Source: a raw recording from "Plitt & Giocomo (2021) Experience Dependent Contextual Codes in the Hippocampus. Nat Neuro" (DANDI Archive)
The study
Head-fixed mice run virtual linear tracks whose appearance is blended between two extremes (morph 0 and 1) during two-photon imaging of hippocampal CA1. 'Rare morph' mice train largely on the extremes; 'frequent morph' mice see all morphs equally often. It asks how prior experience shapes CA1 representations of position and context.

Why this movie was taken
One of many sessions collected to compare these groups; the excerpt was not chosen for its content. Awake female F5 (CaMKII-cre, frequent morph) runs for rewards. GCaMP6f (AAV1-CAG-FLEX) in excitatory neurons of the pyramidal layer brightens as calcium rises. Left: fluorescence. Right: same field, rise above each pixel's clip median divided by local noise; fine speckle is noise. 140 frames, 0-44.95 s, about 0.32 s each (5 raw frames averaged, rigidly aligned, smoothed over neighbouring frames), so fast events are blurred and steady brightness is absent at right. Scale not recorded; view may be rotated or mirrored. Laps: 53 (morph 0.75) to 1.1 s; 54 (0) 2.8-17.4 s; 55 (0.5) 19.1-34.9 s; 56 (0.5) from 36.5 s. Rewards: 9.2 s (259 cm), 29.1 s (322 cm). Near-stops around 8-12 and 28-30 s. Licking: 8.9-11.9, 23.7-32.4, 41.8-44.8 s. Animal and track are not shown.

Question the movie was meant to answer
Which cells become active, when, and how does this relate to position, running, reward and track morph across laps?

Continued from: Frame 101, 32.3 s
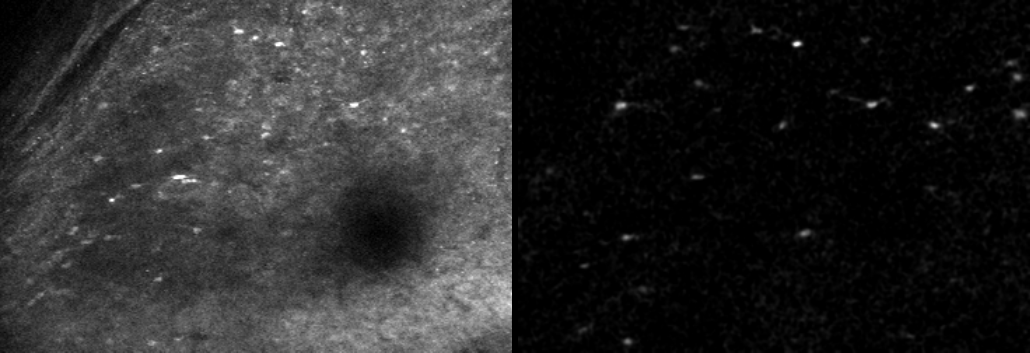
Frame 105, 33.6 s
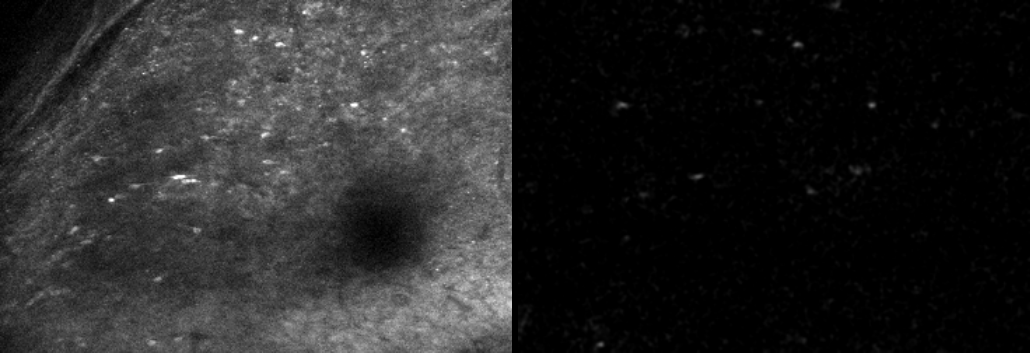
CA1's post-reward ensemble winds down almost together as licking ends (32.4 s) and the mouse runs on. The long-process neuron and a nearby compact soma are strongest around 32.7 s, then dim. By 33.3 s the neuron's process is lost while its soma persists, again fitting faster clearance from thin dendrites. A compact spot beyond the process also brightens by 32.7 s and has nearly gone by 33.3 s; it could be a neighbouring soma rather than more of that dendrite.

Far-edge somata and the branching cell on the opposite side also fade, with no strong replacement. Decay over about 1 s suggests strong firing stopped near 32.7 s. Leaving overlapping place fields or the end of licking could explain this; the close timing cannot separate them.

At 33.6 s the elongated neuron brightens again weakly, well past the reward and at speed, near 390 cm. It also fired late in laps 53 and 54, so this favours a late-track field in addition to its firing before reward. A diffuse patch also appears, perhaps out-of-focus dendrites or tissue movement.

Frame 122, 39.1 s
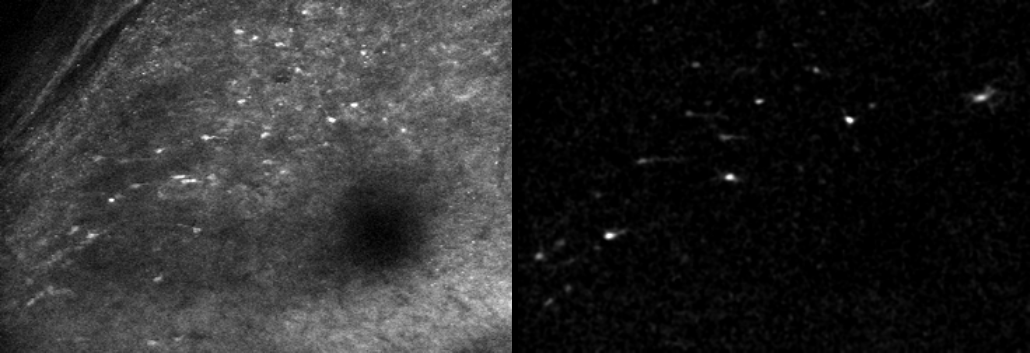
CA1 again becomes more active late on the track: after the lull, several scattered cells rise by 34.6 s, just before lap 55 ends. The two strongest, a compact soma and a neuron whose dendrites fill, did not fire late in lap 54, so the group is mostly different. The elongated neuron does return, and so does a soma with a tapering process from lap 53's end. Four cells recruited around the rewards also brighten weakly together at 34.3-34.6 s, at full running speed, so reward receipt and stopping cannot explain this turn.

In the gap, the dendritic cell keeps only its soma at 35.6 s, and the compact soma that fired in the gap after lap 53 takes over. A branching neuron bursts by 36.2 s, before lap 56 starts at 36.5 s, so that track's cues cannot have triggered it. Another fills its arbor at 37.2 s, about 45 cm into the lap, as its soma did in lap 54 (3.6 s), then is nearly gone by 39.1 s. The late-lap compact soma, lost at 36.2 s, is lit again at 37.2-38.2 s, so it probably fired again rather than cleared slowly.

By 39.1 s, a far-edge cell that was weak since about 35.9 s strengthens and shows dendrites. Three of lap 55's early cells, the mid-field soma and the two near-side neurons with processes, have come on again in the same order, starting at about 90-120 cm against 45-140 cm in lap 55. Both laps are at morph 0.5, and these cells were silent there in lap 54 (morph 0). This supports returning, possibly context-dependent place cells, although so few laps cannot exclude chance.

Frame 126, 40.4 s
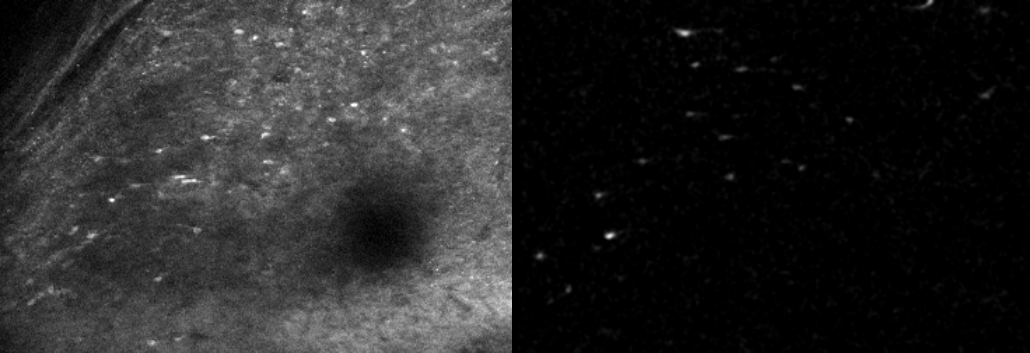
CA1 hands lap 56 (morph 0.5) to another staggered set of neurons, with no reward or licking. Two small somata active at 39.1 s are gone by 39.8 s, while two stronger compact somata hold until then and become weak by 40.4 s, as expected once firing stops or slows. Background speckle also drops late on, so a display or imaging change may exaggerate this shared fade.

Other cells rise against that trend, so the turnover is real. A neuron absent at 39.5 s climbs from 39.8 s to become one of the strongest at 40.4 s, filling a long, thin process, probably a dendrite. A curved process at the field's edge strengthens by 39.8 s, and another soma appears only at 40.4 s. Mid-field, a soma joins by 39.5 s, with faint branches beside it at 39.8-40.1 s.

These separate turns fit overlapping place fields, though running or elapsed time could also order them. One near-side cell stays strong throughout, so its firing is probably prolonged.

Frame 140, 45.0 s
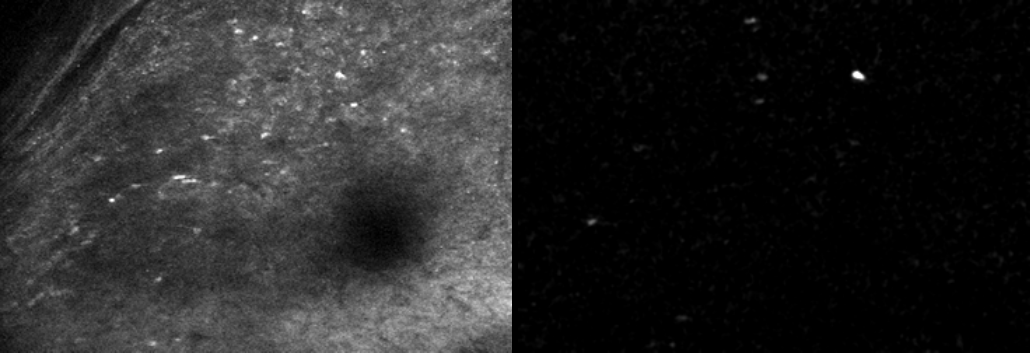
CA1 lets its early-lap-56 ensemble go and, as licking starts (41.8 s), hands activity to a smaller set. The long-process neuron loses its process by 41.1 s and is almost gone by 42.0 s. The persistent near-side cell also fades, so its prolonged firing has probably ended.

The successors take turns, and two are familiar. A compact soma, faint at 42.0 s, is strong at 42.7-43.3 s beside a neuron that fills a curved process; by 44.3 s the first is gone and the second is a dim soma. The second is lap 55's double-burst cell and the first fired at 25.2 s. Both peak about 1.2 s after licking starts, against 1.2-1.5 s in lap 55, while the track position at the peak has moved from about 250 to 287 cm. Reward expectation or slowing therefore fits at least as well as one fixed place, though the double-burst cell began before licking in lap 55 and after it here.

A third soma, faint at 43.3 s, is by 44.3 s the strongest signal and still intense at 45.0 s, obvious even in raw fluorescence, so a large burst or sustained firing is likely. The elongated neuron, active at these positions and during licking in lap 55, stays silent, so neither place nor licking alone drives it. No reward occurs in this lap's excerpt, so delivery cannot explain any of these cells.

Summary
CA1 kept most of its labelled excitatory neurons near their own baseline and passed activity between small, scattered ensembles. Spikes opened calcium channels, and GCaMP6f reported the calcium. Thin dendrites usually lost signal before somata, whose brightness often outlasted the probable firing.

A small group marked lap 53's end (0 s). In lap 54, recruitment was densest at 5-6 s, during running, and at 9-10 s, around the 9.2 s reward: about nine onsets in each second, against a clip mean of about two. Two reward-time cells fired again at 11.6-12.0 s, and after a lull a late-lap group rose at 15.5-16.8 s.

Lap 55 brought an early sequence (19.7-22 s), a second wave around licking onset (23.3-24.6 s), an approach group (27-28 s) and modest reward-time recruitment (29.4-29.8 s). Activity narrowed by 30.4 s, widened after running resumed (31.4-32.7 s), quieted, and rose again late in the lap (34.6 s). Lap 56 brought back several of lap 55's early and lick-onset cells and ended with one intense cell at 45.0 s.

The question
Partly. Which cells became active, and when, is clear, and many returned at the same sites. Four cells that fired early in lap 55 came back in lap 56 in the same onset order, with peaks within about 50 cm of their earlier positions. Over the first 300 cm, activity by position was correlated between the two morph-0.5 laps (r = 0.30; shuffled cells give up to 0.12), but not between either of them and the morph-0 lap (r = -0.04 and 0.00). This fits maps that depend on position and morph. It does not prove it: there is only one morph-0 lap, broken by a pause, and in another session of this mouse two morph-0 laps barely matched (r = 0.08).

Reward cannot be isolated, because both deliveries coincided with near-stops and licking. One soma turned on at both; the other first-reward cells did not. Dense recruitment is not specific to reward, since the running burst at 5-6 s was as large.

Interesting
The elongated neuron was active before both rewards (8.4-9.1 and 27.5-29.1 s), but also near the end of laps 53, 54 and 55 (1.0, 15.5-17.5 and 34.0 s), and was silent at 42-45 s despite licking and matching positions. It may have a late-track field plus reward-approach or slowing drive. I am confident of its identity and unsure of its cause. Unrewarded stops and moved rewards over many laps would separate these.

One soma switched on within a frame of both deliveries, at 259 and 322 cm. Its identity is clear; whether reward or stopping drives it is not. In other work, a CA1 subpopulation moves its firing with the reward (PMC12229899). Omitted rewards would test it.

A compact soma fired at lap 53's end (morph 0.75), at about 270-350 cm in lap 54 (morph 0), and near 50-200 cm in laps 55 and 56 (both 0.5). Its field may shift with morph. The match is firm, the explanation tentative; repeated laps of each morph would test it.

Some neurons filled whole dendritic arbors (1.9-2.3, 10.3 and 36.2 s). Strong bursts or plateaus could do this, and in other work plateaus create place fields, yet many large somatic transients do not (PMC12483510). None of these three cells fired strongly again here. Voltage imaging, plus longer recording, would test whether they were plateaus.

